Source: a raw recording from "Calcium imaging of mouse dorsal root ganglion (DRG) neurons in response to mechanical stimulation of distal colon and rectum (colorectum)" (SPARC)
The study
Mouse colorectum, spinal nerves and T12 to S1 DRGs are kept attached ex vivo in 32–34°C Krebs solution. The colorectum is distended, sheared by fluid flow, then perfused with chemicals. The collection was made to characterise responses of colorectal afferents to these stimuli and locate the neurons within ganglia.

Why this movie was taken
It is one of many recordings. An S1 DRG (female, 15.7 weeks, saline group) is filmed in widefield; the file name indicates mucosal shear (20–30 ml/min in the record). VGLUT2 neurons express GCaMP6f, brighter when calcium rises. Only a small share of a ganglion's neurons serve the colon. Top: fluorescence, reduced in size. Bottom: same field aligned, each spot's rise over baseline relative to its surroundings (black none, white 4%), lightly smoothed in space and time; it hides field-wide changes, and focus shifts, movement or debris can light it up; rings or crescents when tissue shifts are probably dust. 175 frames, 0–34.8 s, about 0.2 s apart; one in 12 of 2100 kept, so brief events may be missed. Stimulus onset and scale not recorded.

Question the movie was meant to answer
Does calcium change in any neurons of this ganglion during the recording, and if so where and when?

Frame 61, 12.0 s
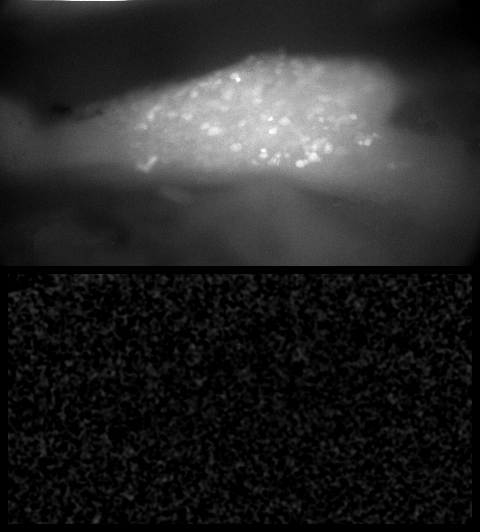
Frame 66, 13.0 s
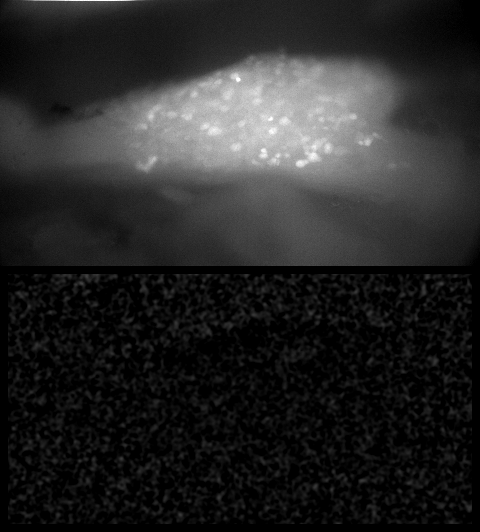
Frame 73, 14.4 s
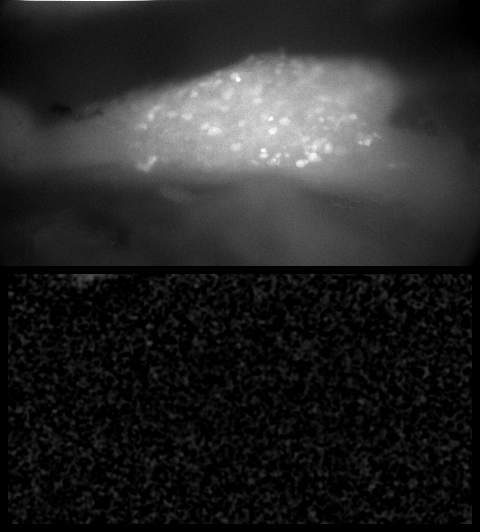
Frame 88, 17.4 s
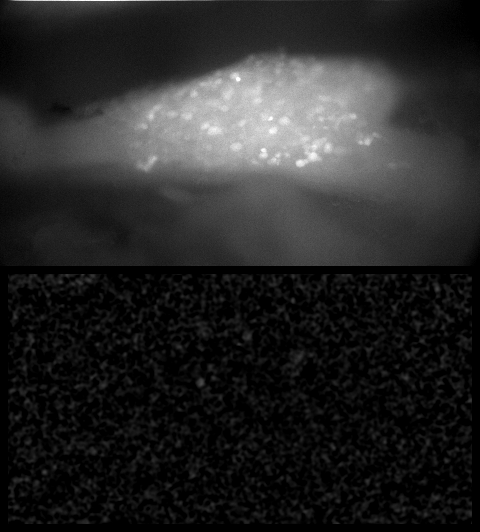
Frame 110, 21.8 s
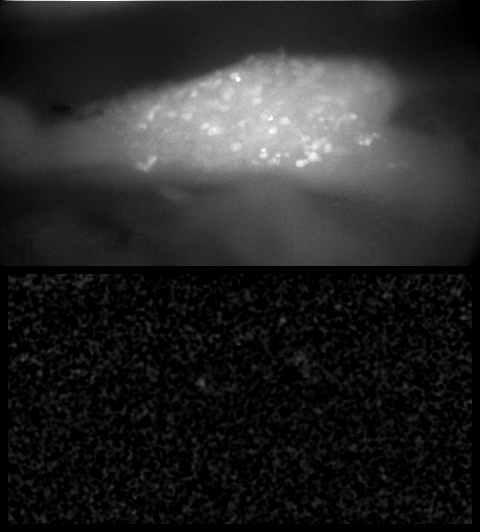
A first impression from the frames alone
The shear-period neuron is reported to respond to distension as well. Seen here: a train confined to the inferred flow period. From the notes, not from these frames: the same site responds during distension and in a second shear test, and is quiet at the start and end of those recordings. The notes cite earlier work with this kind of preparation (PMC6513768) that found mucosal and muscular afferents in S1 but no muscular-mucosal ones. Inference: the cell is either a rare mixed afferent, or a stretch-sensitive afferent recruited because flow raises luminal pressure.

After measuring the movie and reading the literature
One sacral neuron answers both flow and stretch
One nerve cell in a mouse sacral ganglion became active in both recordings of fluid flow through the attached colon and in both recordings of its inflation, but we cannot tell whether flow itself or the stretch it causes is what the cell sensed.

What would settle the mechanism is missing: no luminal pressure, no flow at fixed pressure, no stroking without stretch. The claim kept is therefore a count: one neuron, in one ganglion of one mouse, active in two of two shear and two of two distension recordings.

In the main movie this dim cell, in the half of the ganglion nearer the taper, is silent until after the inferred flow onset at about frame 45. It gives 2-3% transients from frame 59 to 152 and is quiet soon after the field shifts back. In the distension recording at the same focal depth the activity lies within a pixel of the same place (residual shift at most 0.25 px, background correlation 0.99). The other focal layer shows the same. No frame outside stimulation exceeds 3 sd in any of the four, and none of 353 comparison sites passes 2% in all four. The two distension files have similar time courses; I take them as separate trials, less surely than for shear.

Display processing did not create this: I measured the fluorescence panel, and six normalisations agree. Spatial reduction and widefield blur could mix cells at different depths. Keeping one frame in 12 can hide brief events or blur onset times, but would not confine activity to stimulation.

Distension gives 0.95, 2.56, 2.91, 0.66% and 0.48, 1.73, 2.15, 1.04% over four steps. Steps 1-3 stand clear of the grid; step 4 does not in layer 1, where 24 of 353 sites are as large. The published muscular-mucosal rule needs all four pressures, so the label is likely but not secure. The fall at the largest step occurs in both files and argues against traction.

Flow against stretch is unresolved. In layer 2 early flow beats the first distension step (1.66 against 0.46%); in layer 1 it does not (0.32 against 0.94%), and early flow there is indistinct from 16 of 353 sites. One of two pairs supports a flow-specific effect. I hold a true mixed ending and pressure recruitment level at about 40% each. Other measurements against: circular-shift p of 0.06 and 0.07 in two movies, and slight defocus at step 4 in layer 2.

The nearest paper, PMC6513768, found no muscular-mucosal cells among about 66 in S1, as the reader said. A review puts them at about a quarter of mechanosensitive pelvic afferents, with pelvic cell bodies in L6-S1. What is left as new is one S1 candidate. The source paper pools L5-S1 and counts male mice only.

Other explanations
1) Low-threshold muscular afferent recruited because flow raises luminal pressure or wall stretch: about 40%, level with the dual ending. For: whole-period shear means (0.9-1.05%) resemble the first distension step (0.5-0.95%); in layer 1 peaks are equal; stimuli are driven from pressure columns. Against: the stronger early flow response in layer 2. Ganglion displacement is a poor pressure gauge. Not testable here.
2) Stretch- or tension-sensitive afferent excited by gut contractions evoked by both stimuli: about 15%. For: irregular grouped transients. No colon movie; untested.
3) Traction, motion or focus artefact: under 5%. Against: signal falls at the largest displacement while local contrast is 1.015 of baseline in layer 1, and dust-free normalisation gives the same result. In its favour: layer 2 step 4 contrast is 0.972, so defocus could add to the fall there.
4) Two somata at one x,y: under 10%. Layer 1 alone (one focal plane, correlation 0.99) holds both responses; depth between layers is not registered.
5) Spontaneous activity: under 5%. 0 frames >3 sd outside stimulation in 4 of 4 recordings.
6) Non-colonic afferent moved by the stimulus: about 5%; no tracer.
The first three causes overlap with one another.

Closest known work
NEAREST: PMC6513768 (opened). Same group, kind of preparation, stimuli and classes. 791 lumbosacral afferents; muscular-mucosal 18.4% of L6 but absent from S1 (8.3% of cells, about 66 by arithmetic). Same: shear-plus-distension cells in a lumbosacral ganglion. Left as new: one such candidate in S1. Its authors equate shear with mucosal stroking and, in the passages read, do not control pressure during flow.
PMC7991386 (opened): same classes, L5-S1 pooled.
PMC6288476 (opened at passages): review; muscular/mucosal afferents are about 25% of mechanosensitive pelvic afferents in mouse, low threshold; pelvic cell bodies in L6-S1. A mixed S1 cell is therefore expected.
PMC3025511, PMC2838514: tried, not in the open collection.
Searches 19-25 and 30 gave nothing closer in titles and abstracts.

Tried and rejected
Dust and fixed camera artefact: rejected. Motion: signal does not follow displacement. Dust entering the reference ring at step 4: tested and rejected. Site B as the reported cell: rejected. Layers 1 and 2 as two cameras on one trial: rejected for shear (onsets 45 and 29, lag correlations -0.01 to -0.3); less certain for distension (0.82 at 3 frames lag; unequal step offsets). If those were one trial, distension would count as 1 trial, not 2. Single-frame peak comparison of flow with step 1 (3.7 against 2.4-3.0%): dropped as unfair across windows of unequal length and replaced by matched windows. Circular-shift test: weak. Not testable: 60 Hz data, since only 1 in 12 frames was kept.

